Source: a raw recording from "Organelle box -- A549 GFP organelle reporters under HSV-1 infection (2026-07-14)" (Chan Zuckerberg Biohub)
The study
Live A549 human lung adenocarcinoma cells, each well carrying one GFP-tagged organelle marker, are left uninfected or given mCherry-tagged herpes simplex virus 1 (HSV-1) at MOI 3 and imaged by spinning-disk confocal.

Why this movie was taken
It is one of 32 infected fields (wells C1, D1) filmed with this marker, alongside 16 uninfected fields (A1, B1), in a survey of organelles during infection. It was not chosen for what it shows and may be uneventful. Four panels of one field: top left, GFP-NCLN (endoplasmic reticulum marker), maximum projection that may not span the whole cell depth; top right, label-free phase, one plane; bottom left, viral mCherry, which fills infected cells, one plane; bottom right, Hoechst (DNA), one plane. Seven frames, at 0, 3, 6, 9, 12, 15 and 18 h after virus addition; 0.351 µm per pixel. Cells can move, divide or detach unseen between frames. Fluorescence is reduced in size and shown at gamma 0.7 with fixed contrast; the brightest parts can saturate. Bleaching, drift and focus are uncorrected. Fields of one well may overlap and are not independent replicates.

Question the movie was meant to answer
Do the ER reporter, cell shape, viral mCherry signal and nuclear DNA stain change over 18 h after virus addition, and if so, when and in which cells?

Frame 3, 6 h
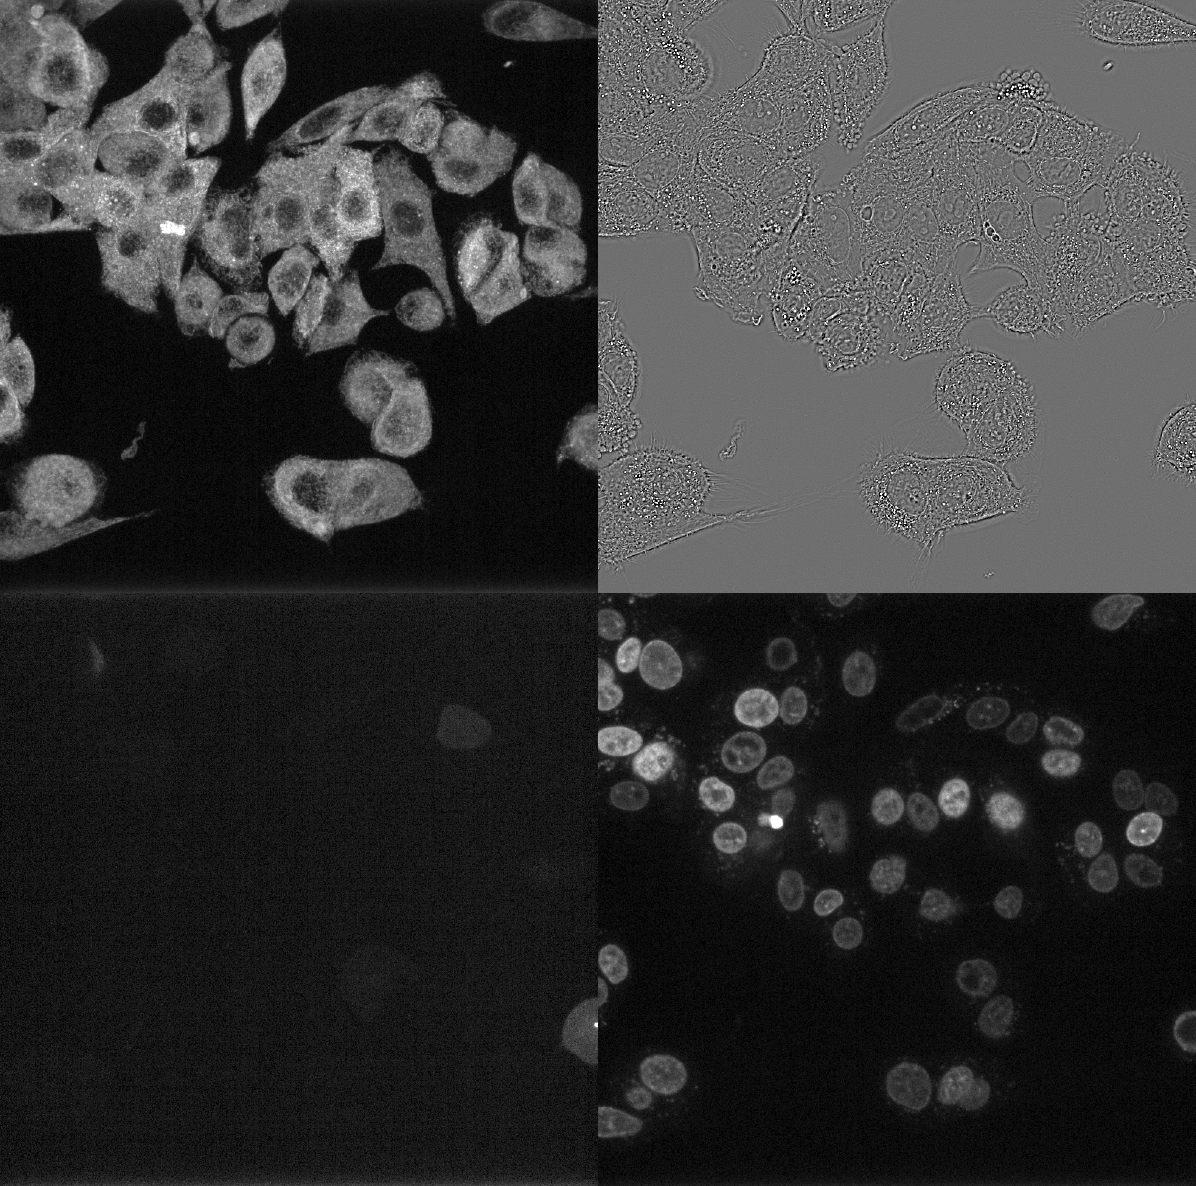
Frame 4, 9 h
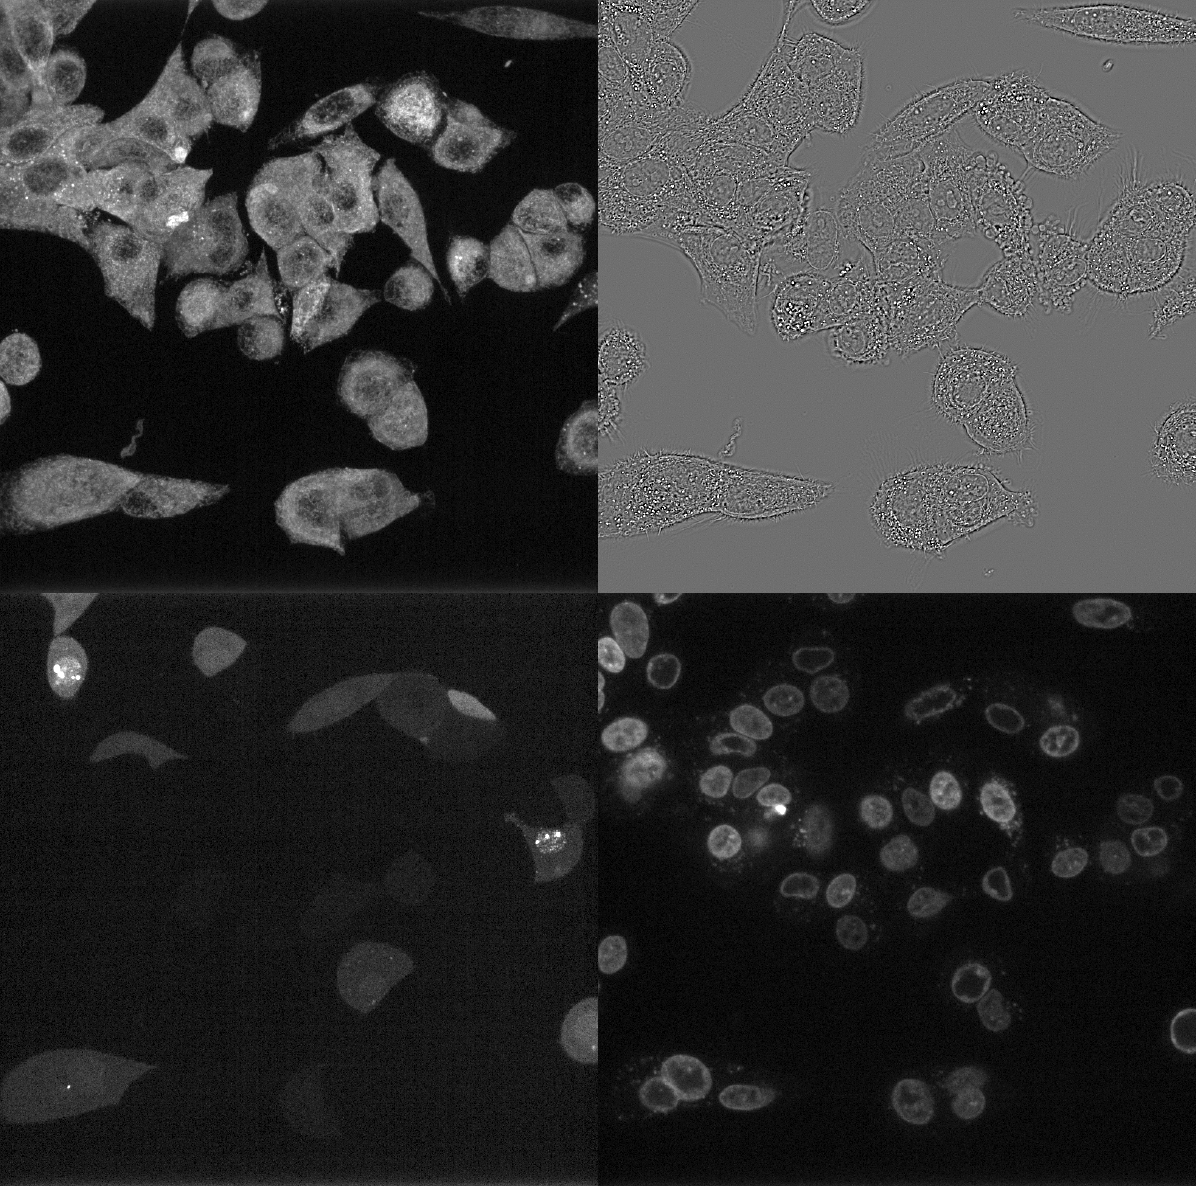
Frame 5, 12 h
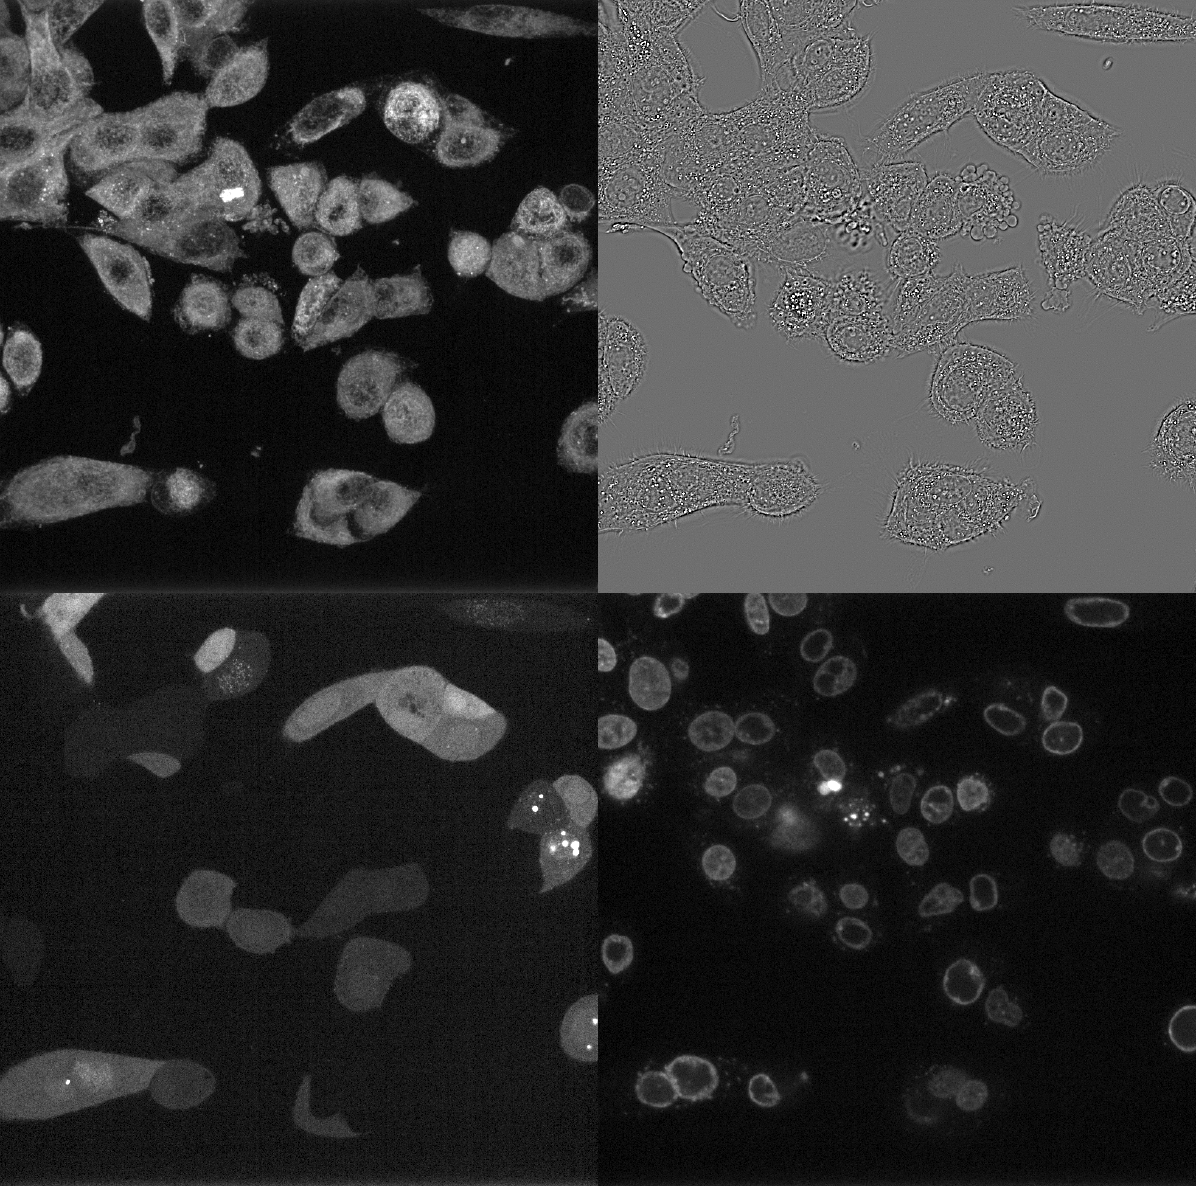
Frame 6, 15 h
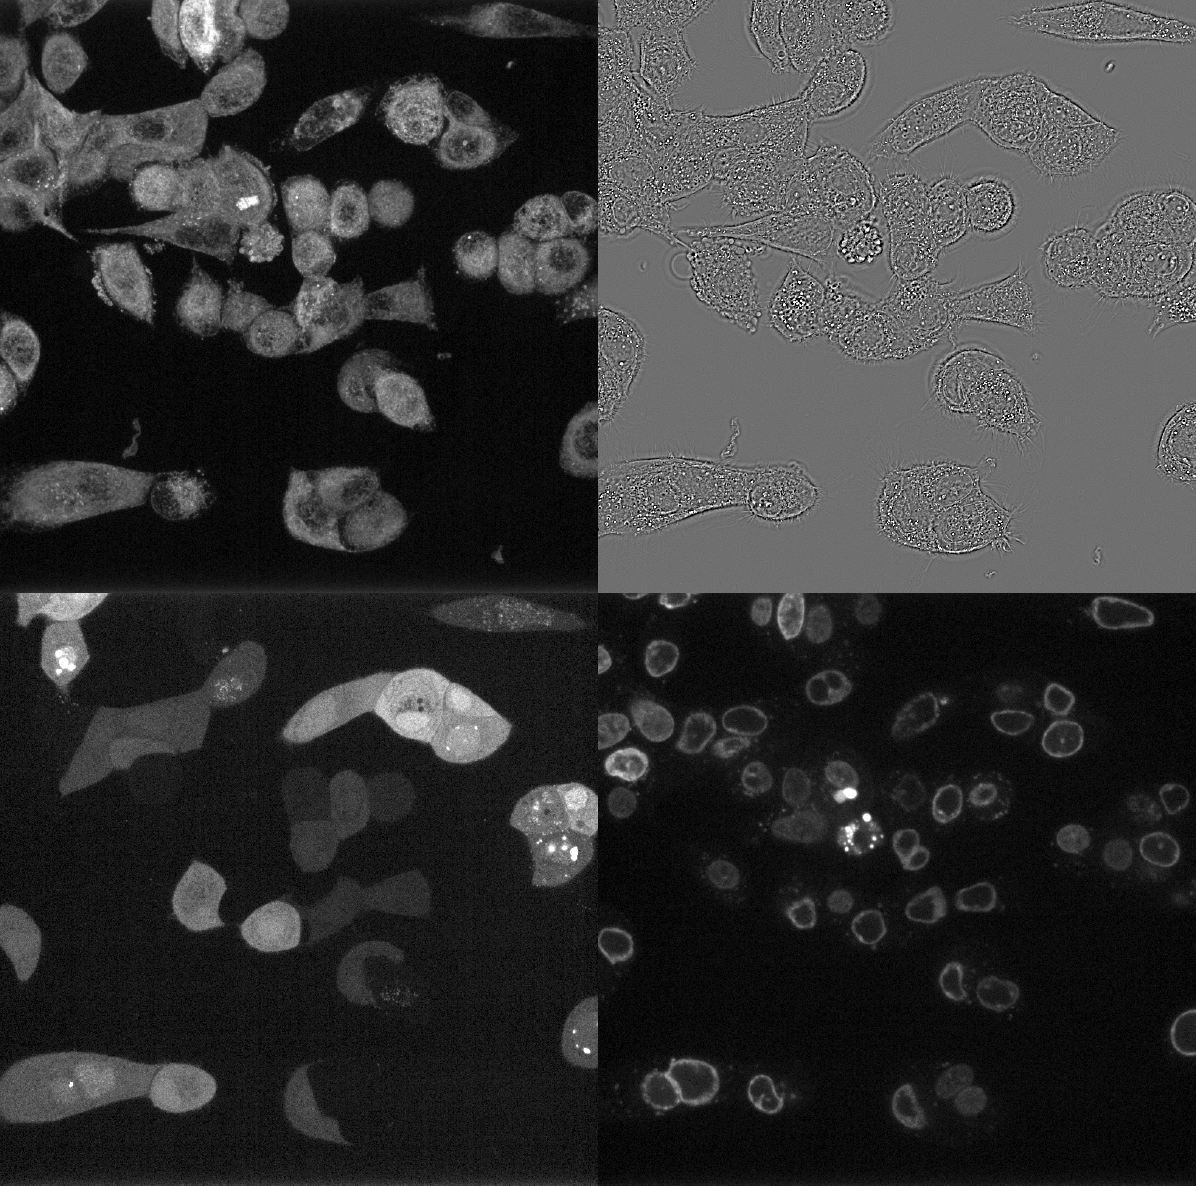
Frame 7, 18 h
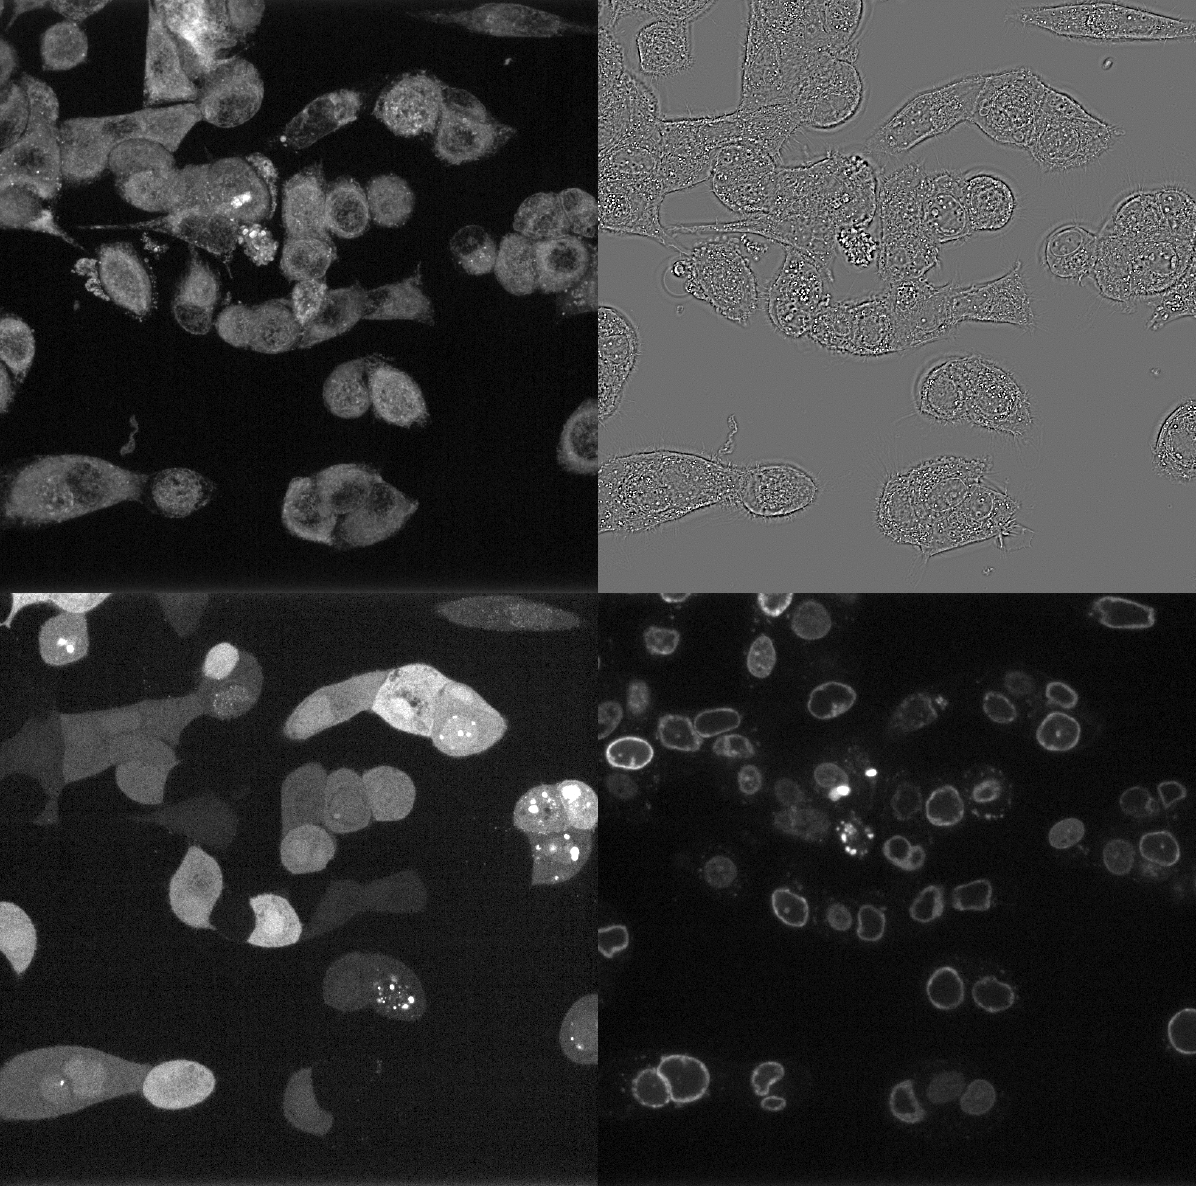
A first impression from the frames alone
Viral mCherry foci form in some infected cells regardless of total brightness. Seen: several cells with only modest diffuse mCherry carry puncta over or near rimmed nuclei. The much brighter group at the top of the central island lacks comparable large foci. Known: protein aggregation usually depends on concentration. Inference: if overexpression alone made the foci, the brightest cells should have them, so the foci may instead mark a viral stage or an alternative infection state (assemblies, condensates, or sequestration in a stressed cell). The tagged viral protein is not stated and saturation could hide foci in bright cells, so the meaning is open.

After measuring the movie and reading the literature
Viral red protein clumps in some infected nuclei
In about a fifth of the red-labelled nuclei counted in four herpes-infected fields, the virus's red label gathers into bright dots that tend to persist; dots are commoner in brighter nuclei, but many equally bright nuclei stay smooth, and the cause is untested.

What fails first. The reader's claim that viral foci form regardless of brightness is not upheld. At the last frame, strong foci favour brighter nuclei over the range 3-120 (22 of 134; within-field AUC 0.72). The bright top group, offered as the smooth contrast, contains a cell with two foci at 12 h and five at 18 h. In the very brightest nuclei absence means little: only 26% of moderate synthetic foci were recovered there. The tests that would name the cause, namely the tag's identity, capsid and chaperone stains, z-stacks and unsaturated raw data, cannot be run here.

What is seen. HSV-1 clears host DNA to the nuclear rim, and in some such cells mCherry forms dots. They occur in 32 of 167 mCherry-positive nuclei at the last frame of four infected fields from two wells, and in 0 of 795 uninfected nucleus-frames and 0 of 461 at 0-3 h. By eye the large ones lie mainly inside Hoechst rims, and fine grains coarsen into bigger foci in several cells. My automatic inside/outside count was spoiled by bright cell edges and favoured the nucleus in only two of four fields. Foci did not prefer Hoechst-dark zones overall.

What survives of the idea. Brightness is an incomplete predictor. At middle brightness (16-64) 54 of 67 nuclei stay smooth, with no trend resolved, though power is low. At the same starting brightness, 18 of 21 foci nuclei keep foci over 3 h, while 9 of 62 smooth nuclei gain them. This is a lasting difference between cells, but stable aggregates would show it too. Foci over nearly no diffuse signal do occur, as in the cell pair at 15 h, yet only 2 of 29 traced onsets were so dim. Infection stage, read from Hoechst rimming, separated the groups only weakly at the last frame.

Cause, inferred and untested. A fusion protein gathering in nuclei is likeliest. The nearest paper opened, PMC3432071, shows tagged VP26 making grains, cytoplasmic dots and nuclear aggregates. Against it, most nuclei here have no foci, and the record says mCherry fills cells. Plain concentration-driven aggregation is a serious rival; quality-control domains (PMC2752995) are a weaker one.

Processing cannot explain the large foci, since mCherry is one plane and controls are clean, but clipping and single-plane sampling can hide foci. No paper accompanies the data. New here are only the count in A549 and the persistence at matched brightness; the kind of structure is known.

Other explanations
(1) Plain concentration-driven or late aggregation of the red reporter: 30%, raised after the extra test. For: strong foci rise with brightness over 3-120 (AUC 0.72); saturation hides foci in the brightest nuclei. Against: no trend within 3-64 (low power), 54 of 67 nuclei at 16-64 stay smooth, and persistence at matched brightness 18/21 vs 9/62; but persistence is also what stable aggregates would show. (2) Host quality-control sequestration (VICE-like domains): 10%. For: known HSV-1 nuclear foci. Against: no marker here; VICE domains form at 2-3 h, earlier, though efficient at high expression. (3) Infection stage, as a contributor: Hoechst rim index separates foci from smooth nuclei only at the last frame (2.40 vs 1.77, p=0.047), not at 12 h (1.72 vs 1.98, p=0.44), 15 h (p=0.13) or 18 h (p=0.20); uncorrected for multiple tests. (4) Autofluorescence, bleed-through or noise: under 5% for large foci (0/795 control nucleus-frames). Weak hits near threshold, some at cell edges, remain possible. (5) Single-plane sampling: can make foci cells look smooth (9/40 lose foci); cannot make large foci.

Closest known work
Nearest, opened: PMC3432071, fluorescent VP26 HSV-1. Same: nuclear grains, nuclear aggregates increasing with time, cytoplasmic dots. Differs: known fusion, other cell lines, most nuclei affected; I saw no test of foci against diffuse signal in the passages read. What is left as new is only the count in A549 (32/167) and the persistence at matched brightness. Opened: PMC2752995, VICE domains, nuclear misfolded-protein and chaperone foci, earlier onset. Opened: PMC7948757, VP26-eYFP/gM-mCherry live imaging at MOI 3, different question. Opened: PMC12204162, VICE domains as nuclear aggregates, no mCherry foci in passages read. Abstract only: PMC3116869, pseudorabies VP26-mRFP accumulating in nuclei versus a cell-filling reporter, two deliberate viruses in neurons. Abstract only: PMC10374626, HSV-1 cell-to-cell heterogeneity.

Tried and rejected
Foci in Hoechst-poor zones, all nuclei: mean percentile 0.57, 0.47, 0.46, 0.45, none different from chance (p 0.11-0.57). Oval cell's neighbour: 0.42 (p=0.12), 0.28 (p=0.02), 0.42 (p=0.14) at 12, 15, 18 h; pair cell 0.45 (p=0.32) and 0.55 (p=0.73); so no link to replication compartments shown. Nuclear versus cytoplasmic density: 2.0, 0.8, 0.4, 0.7 at first, 3.7, 1.7, 0.4, 0.8 after an edge filter; edges still contaminate it. First detector counted noise and was replaced. Could the processing have made this? Fluorescence is one plane for mCherry, not projected, so projection cannot make the foci, but one plane can miss them. Downsizing, gamma and compression may merge or hide small grains; the fixed-contrast ceiling clips bright nuclei, so the apparent absence of foci there may be produced by display. Three-hour gaps limit tracing, and only four of 32 infected fields were seen. Segmentation misses some nuclei.

